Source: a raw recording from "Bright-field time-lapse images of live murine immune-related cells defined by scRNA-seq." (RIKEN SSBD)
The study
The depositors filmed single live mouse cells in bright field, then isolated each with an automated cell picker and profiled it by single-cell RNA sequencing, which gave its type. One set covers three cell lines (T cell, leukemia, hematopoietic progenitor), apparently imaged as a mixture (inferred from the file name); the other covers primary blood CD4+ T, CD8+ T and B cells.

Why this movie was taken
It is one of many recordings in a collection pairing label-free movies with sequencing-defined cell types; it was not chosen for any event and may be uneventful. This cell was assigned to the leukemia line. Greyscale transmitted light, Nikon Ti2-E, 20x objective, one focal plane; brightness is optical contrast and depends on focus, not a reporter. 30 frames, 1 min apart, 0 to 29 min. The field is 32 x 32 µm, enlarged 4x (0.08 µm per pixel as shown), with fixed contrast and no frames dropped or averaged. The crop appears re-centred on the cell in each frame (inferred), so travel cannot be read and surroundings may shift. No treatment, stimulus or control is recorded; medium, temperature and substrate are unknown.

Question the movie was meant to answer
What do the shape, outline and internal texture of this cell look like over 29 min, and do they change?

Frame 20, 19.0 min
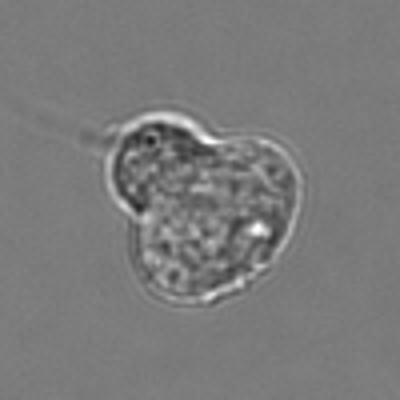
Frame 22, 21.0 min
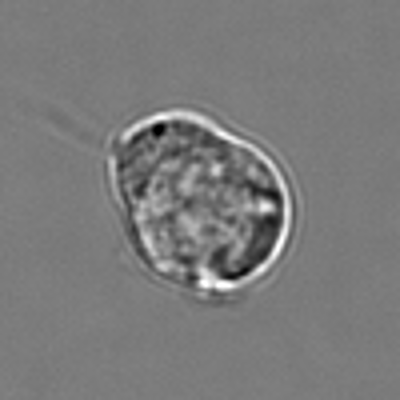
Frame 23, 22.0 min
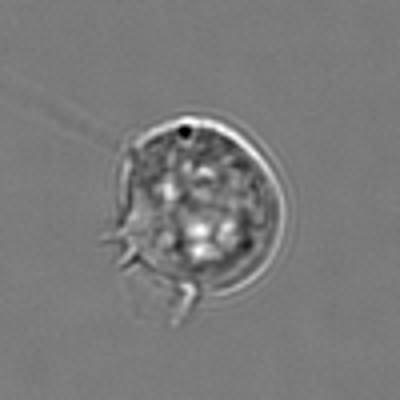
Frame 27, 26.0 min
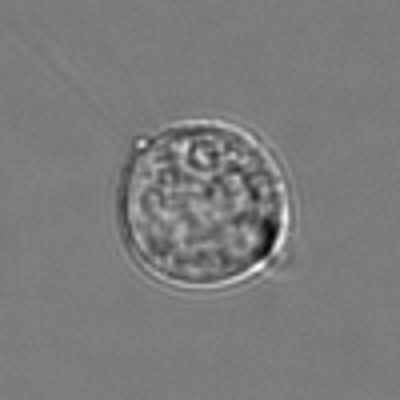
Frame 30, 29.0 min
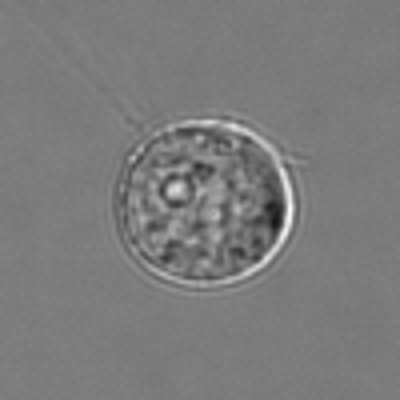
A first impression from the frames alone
The cell dissolves its rear before its front falls quiet, then stays round. The frames show an order of events. The lobe's notches fade and the lobe merges with the body at 19-22 min. The opposite side still makes a thick fold (20 min), a broad bulge (21 min), forked spikes with a veil (22 min) and a stalk about 3 µm long (23 min). Only after 24 min does protrusion shrink to small tufts, and the cell then stays about 13 µm across. In motile leukocytes, rear RhoA-ROCK-myosin activity and front actin assembly are known to support each other. I infer that this cell lost contraction at the rear first and that the front, with nothing opposing it, wandered and then died down. Loss of adhesion, cooling, handling or early mitosis could give the same round end state, and no molecule was seen.

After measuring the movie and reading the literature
Leukemia cell loses its knob, then stays round
In one film, a mouse leukemia cell lost its rounded knob, pushed out a last stalk elsewhere about three minutes later, and was round for the final five frames; why it did so, and whether other cells do it in that order, cannot be told from these pictures.

What the claim needs and lacks comes first. A rear-first rule needs more than one rounding cell, proof that the knob is the rear, and markers for myosin, actin and DNA. There is one event in one cell; none of the three other leukemia cells rounds; the crop hides travel; no molecule was imaged.

The shape change itself is real. For 18 min this cell is a body about 12 um wide with a rounded knob on one side and ruffles, folds and spikes elsewhere. From 18 to 23 min the knob shrinks from 7.0 to 0.7 um beyond the body circle. An inclusion from the knob travels from 8-10 to 2.7 um from the body centre (identity by eye). For the last five frames the cell is a smooth disc with small tufts and a thread still visible. The knob seems mainly absorbed: the body radius rises 8%, and blur would lower it. But outline area falls 16%, the inclusion crosses focus, and the lobe turns about 45 deg from the thread, so partial tilting is likely and full tilting is not excluded.

The order is weaker than stated. The lobe side is last above 2 um at 21 min, the rest of the margin at 24 min. The 3-min lag holds across two thresholds, two axes and four sector widths, though not at a third threshold where the outline broke up. The rest of the margin was already low at 19-21 min. Both ends declined together, and one burst at 22-24 min makes the lag. It is mostly a single stalk, which could be a collapsing fold. Protrusion direction had varied as widely before the knob went, so wandering is not a result of its loss.

The cause is untested. Blocking ROCK gives long unretracted tails in T cells and elongated adherent shapes in leukemia lines; in mitotic rounding the retracting edge carries active RhoA. Gained or evened-out tension fits an absorbed knob at least as well. The nearest paper opened reports T cells that lose a stable uropod yet keep multiple lamellipodia after receptor stimulation. What remains new is one unstimulated example.

I favour ordinary rounding of unknown trigger (about 60%), with early mitosis (20%) and tilting (12%) as rivals. The re-centred crop could not create a knob loss but hides travel and neighbours; one plane and 1-min sampling leave tilt and the stalk's nature open. No frames repeat and none were dropped or averaged. No source paper was found.

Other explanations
1. Early mitotic rounding, about 20%. For: smooth sphere in about 6 min, thread like a retraction fibre, larger radius. Against or missing: no chromosomes resolved, tufts persist, only five round frames.
2. Rear contraction lost first and the front decays as a consequence (the reader's reading), about 8%. For: 3-min lag. Against: non-lobe side already low at 19-21 min; direction varied before lobe loss; known ROCK-inhibition shapes differ.
3. Lobe tilted or rolled under the body as the main event, about 12%. For: inclusion crosses focus, lobe turns about 45 deg from the thread, outline area falls 16%. Against: inscribed radius rises 8%, not explained by blur; no overlap outline such as the T cell shows. Partial tilt is likely alongside absorption.
4. Cooling, light, handling or partial detachment as trigger: overlaps with the best explanation and with 1; not testable from one crop without neighbours.
5. The late stalk is a collapsing fold or a tether seen edge-on, not new protrusion: about 35%, compatible with any of the above. It would remove most evidence for the order.

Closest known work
Nearest: PMC2928276 (opened, passages): TCR activation gives T cells without a stable uropod but with multiple lamellipodia, through Rac and reduced ERM phosphorylation. Same: rear structure lost while protrusion continues. Differs: stimulated T cells; no minute-by-minute order of spontaneous rounding in the passages read. Left as new: one unperturbed leukemia cell with a 3-min lag, not established as a rule.
PMC2808253 (opened, passages): nocodazole T cells lack a stable uropod, with small ones forming then retracting; ROCK inhibition elongates the uropod while the front ruffles. Differs: drugs; speaks against rear ROCK loss here.
PMC9763939 (opened, passages): CLL lines with uropods; Y27632 gives elongated adherent cells, CK1 inhibition less polarised ones. Differs: human B-lineage lines, confinement, drugs.
PMC13279283 (opened, passages): Rac and Rho activate each other across the cell; blebbistatin stops Rho from activating Rac. This supports the general idea that a front can depend on rear contraction. Differs: optogenetic activation, no natural rounding sequence in the passages read.
PMC4910015 (opened, passages): mitotic rounding with retraction fibres and active RhoA at retracting edges. Differs: adherent cells.
PMC3808352, PMC12456409, PMC7010256: search listings only, not opened.

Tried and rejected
Strictest mask threshold (k=12): outline broke up and the lag vanished there; discarded as a segmentation failure. Automatic spot picking: wrong spot in several frames (for example 9, 14, 16, 20), so only frames agreeing with the eye were used. Total excess area: falls steadily and does not separate the ends. Volume from diameters by eye: not used, height unknown. Focus as the cause of the radius rise: rejected. Other rounding leukemia cells: none. Two final literature searches (mitosis in migrating lymphocytes; polarised-round switching) were refused at the search limit, so absence from print is not established.

